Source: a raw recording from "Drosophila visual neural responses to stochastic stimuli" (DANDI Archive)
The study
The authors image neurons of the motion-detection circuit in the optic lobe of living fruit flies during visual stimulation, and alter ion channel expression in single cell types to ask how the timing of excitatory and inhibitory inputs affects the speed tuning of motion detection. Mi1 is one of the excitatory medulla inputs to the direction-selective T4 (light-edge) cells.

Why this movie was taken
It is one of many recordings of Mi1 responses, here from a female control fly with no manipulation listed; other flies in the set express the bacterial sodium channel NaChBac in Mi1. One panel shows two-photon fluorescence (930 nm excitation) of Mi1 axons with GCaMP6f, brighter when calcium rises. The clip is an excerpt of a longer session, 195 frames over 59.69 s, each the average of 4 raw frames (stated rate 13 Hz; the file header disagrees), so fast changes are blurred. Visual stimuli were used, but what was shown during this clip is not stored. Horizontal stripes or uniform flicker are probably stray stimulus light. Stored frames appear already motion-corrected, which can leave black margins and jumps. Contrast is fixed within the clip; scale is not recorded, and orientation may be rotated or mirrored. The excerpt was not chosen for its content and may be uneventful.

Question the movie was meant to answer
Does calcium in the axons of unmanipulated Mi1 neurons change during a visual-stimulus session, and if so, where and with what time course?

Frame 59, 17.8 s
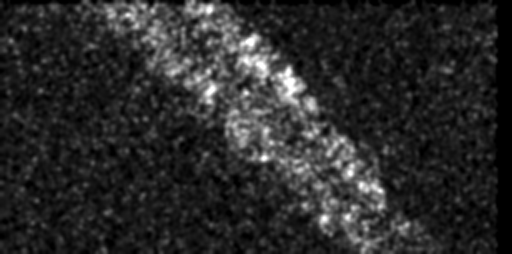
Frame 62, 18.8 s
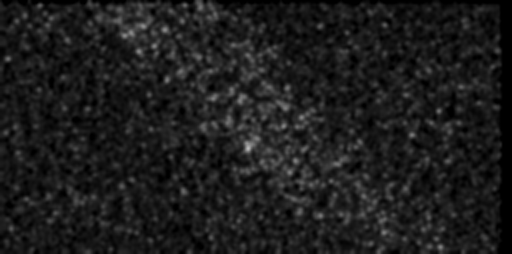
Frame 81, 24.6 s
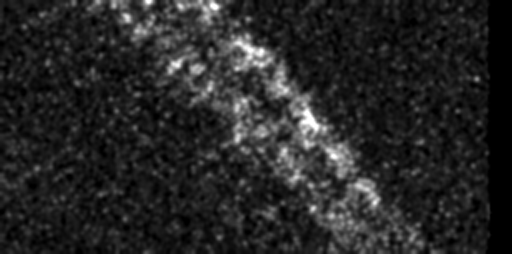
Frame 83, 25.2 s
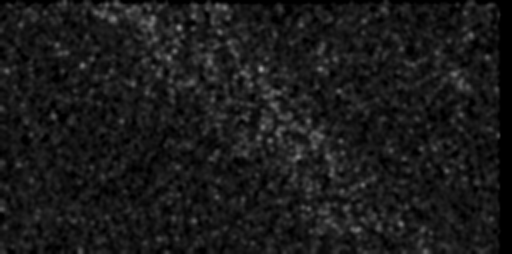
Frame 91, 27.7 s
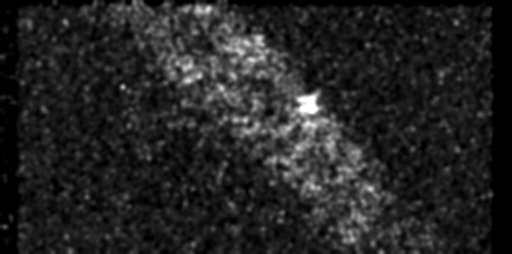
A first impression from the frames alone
One Mi1 arbor may be traceable through most of the minute, with large brightness differences at the same site. Seen: a compact patch returns to nearly the same place in steady views at 11.7, 13.5, 16.9, 28.9, 30.5, 39.7 and 59.7 s. It is intense at 28.9, 30.5 and 59.7 s, but weak at 13.5, 35.7 and 45.8 s. The notes describe several of these appearances as separate clumps; the sheets suggest one site. Inference: if it is one terminal, its calcium varies strongly between visits separated by seconds, and the clip holds a gated, minute-long record of one column. Strong expression could explain why it stands out, but not why it varies. Its outline changes from bar to patch to open arc (52.6 s), so small depth differences remain a serious rival.

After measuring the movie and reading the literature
One fly visual neuron flickers on its own
In one fly, one spot of visual-neuron terminal keeps its place for a minute but brightens and dims several-fold together with a second spot in the same narrow strip, which is most simply explained by calcium changes in one Mi1 cell even though the brain rocks about every three seconds.

Tests that would settle this could not be run: the stimulus log, a calcium-insensitive channel and a z-stack are missing. What follows is one site in one fly.

Mi1 cells carry light-ON signals to T4, with column-bound arbors at about M9/M10. The first reader suggested that one arbor could be followed through the minute while its brightness changed, with focus as the rival.

The site is real and stays put: in its brightest frames the centroid keeps within 6 px of its mean, in a spot about 21 by 13 px. The worry about focus was right in general. The brain shifts about every 3 s, and the two ends of the cycle show different tissue. I kept the 81 of 195 frames, in 20 visits, that matched one plane.

There the site still runs from 1.7 to 21.4 units: relatively bright in 7 of 20 visits, dim in 5. My first contrast, 3.6-fold between frames chosen by the site itself, was circular; the same choice gives 2.1 to 2.9-fold elsewhere. Chosen instead by a partner spot 44 px away in the opposite row, the site still differs 2.67-fold with similar template match. The two spots covary at r 0.83, against 0.32 at most for shifted traces, hold at 0.78-0.87 in five stricter subsets, including frames where the margin was stable, and agree in 16 of 20 visits. Held-out visits are predicted by the partner (R2 0.77), not by the rest of the image (0.01), although some other spots also score near zero.

Against this: the change is a strip, not two points. Places beside the partner and between the spots rise 1.4 to 1.8-fold and one same-row spot falls to 0.81, while other same-row spots stay within 10%. Band, match and shift explained 48% of the variance in a looser test, and the fastest drop coincides with a poorer match. An oblique cell tilting out of plane is not excluded.

The best reading is calcium in one Mi1 column (about 85%). One cell rather than two neighbours, and visual drive, are inferred. Averaging four raw frames and motion correction could produce single-frame jumps and mixed planes, but not easily the changes that persist in stable-margin frames. The clip is one minute of a longer session, so rates mean little.

In other movies, pairs chosen as the best covary in 3 of 5, but only 1 of 5 is clearly specific.

This is ordinary biology: Mi1 terminals are routinely imaged one by one during visual stimulation (PMC13211874). The source paper could not be read. What remains new is only that a gated trace can be recovered from a dim, moving recording.

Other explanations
1. Focus or tilt bringing one strip in and out of plane (about 12%). For: cyclic motion, band brightness follows margin (r 0.49), strip-shaped footprint, falls in match at some steps. Against: equal match and sharpness, persistence in stable-margin frames, other same-row spots (310,126; 365,196; 272,88) change only 1.05-1.10, rest of image predicts nothing. A tilted oblique cell alone leaving the plane is not excluded.
2. Lateral misregistration (about 2%): needs about 12 px to drop 14.3 to 4.9; persists with shift <=2 px.
3. Averaging of 4 raw frames mixing planes: may make single-frame jumps; an 8 px blur lowers the site only to 9.0, and stable-margin frames still show it (n 29).
4. Selection: inflates the 3.6-fold figure (other spots 2.1-2.9 by the same choice), not the 2.67-fold chosen by the partner.
5. Strong expression: explains prominence, not change.
6. Shot noise: excluded by the partner correlation.
7. Two adjacent cells rather than one: about 20%, still calcium.
8. Bleaching: bright visits recur at 32.6 and 59.7 s, but the site is weaker on average in the second half (ratio 2.64 to 1.92; 15 of 20 bright frames in the first half against 46 of 81 gated frames).

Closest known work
Nearest: PMC13211874 (passages opened): Mi1 GCaMP6f, hand-selected axon terminals, responses to light ON and ternary noise. Same: per-terminal Mi1 calcium during visual stimulation. Differs: known stimuli, many cells, averaged responses. Left as new: only a gated, gap-filled trace of one column in one raw clip.
PMC5435463 (passages opened): Mi1 arbors at about M9/M10 define single columns; anatomy only, supports the one-column reading.
PMC6079023 (passages opened): Mi1 calcium pooled over M8-M10, optogenetic, ex vivo.
PMC8967382 (passages opened): motion-corrected terminal ROIs of lamina neurons; some have receptive fields off screen.
PMC9474608 (source): not available.

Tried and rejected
Raw trace without gating: mixes two phases. Looser gate with regression: cannot exclude focus. First statement that neighbours change by 13% or less and only one other place changes: withdrawn, wrong (0.77 at 295,111; 1.43-1.77 near the partner). The 3.6-fold figure as evidence: withdrawn as circular. Held-out prediction from the rest of the image: 0.01 here; finds a case elsewhere (0.65 and 0.42). Simulated shift and blur: do not reproduce it at the shifts left. Return every ~3 s in the site residual: weak (0.19). Seed maps elsewhere: best distant pixel r 0.43-0.72. Other-movie pairs: mostly not specific. Literature searches.

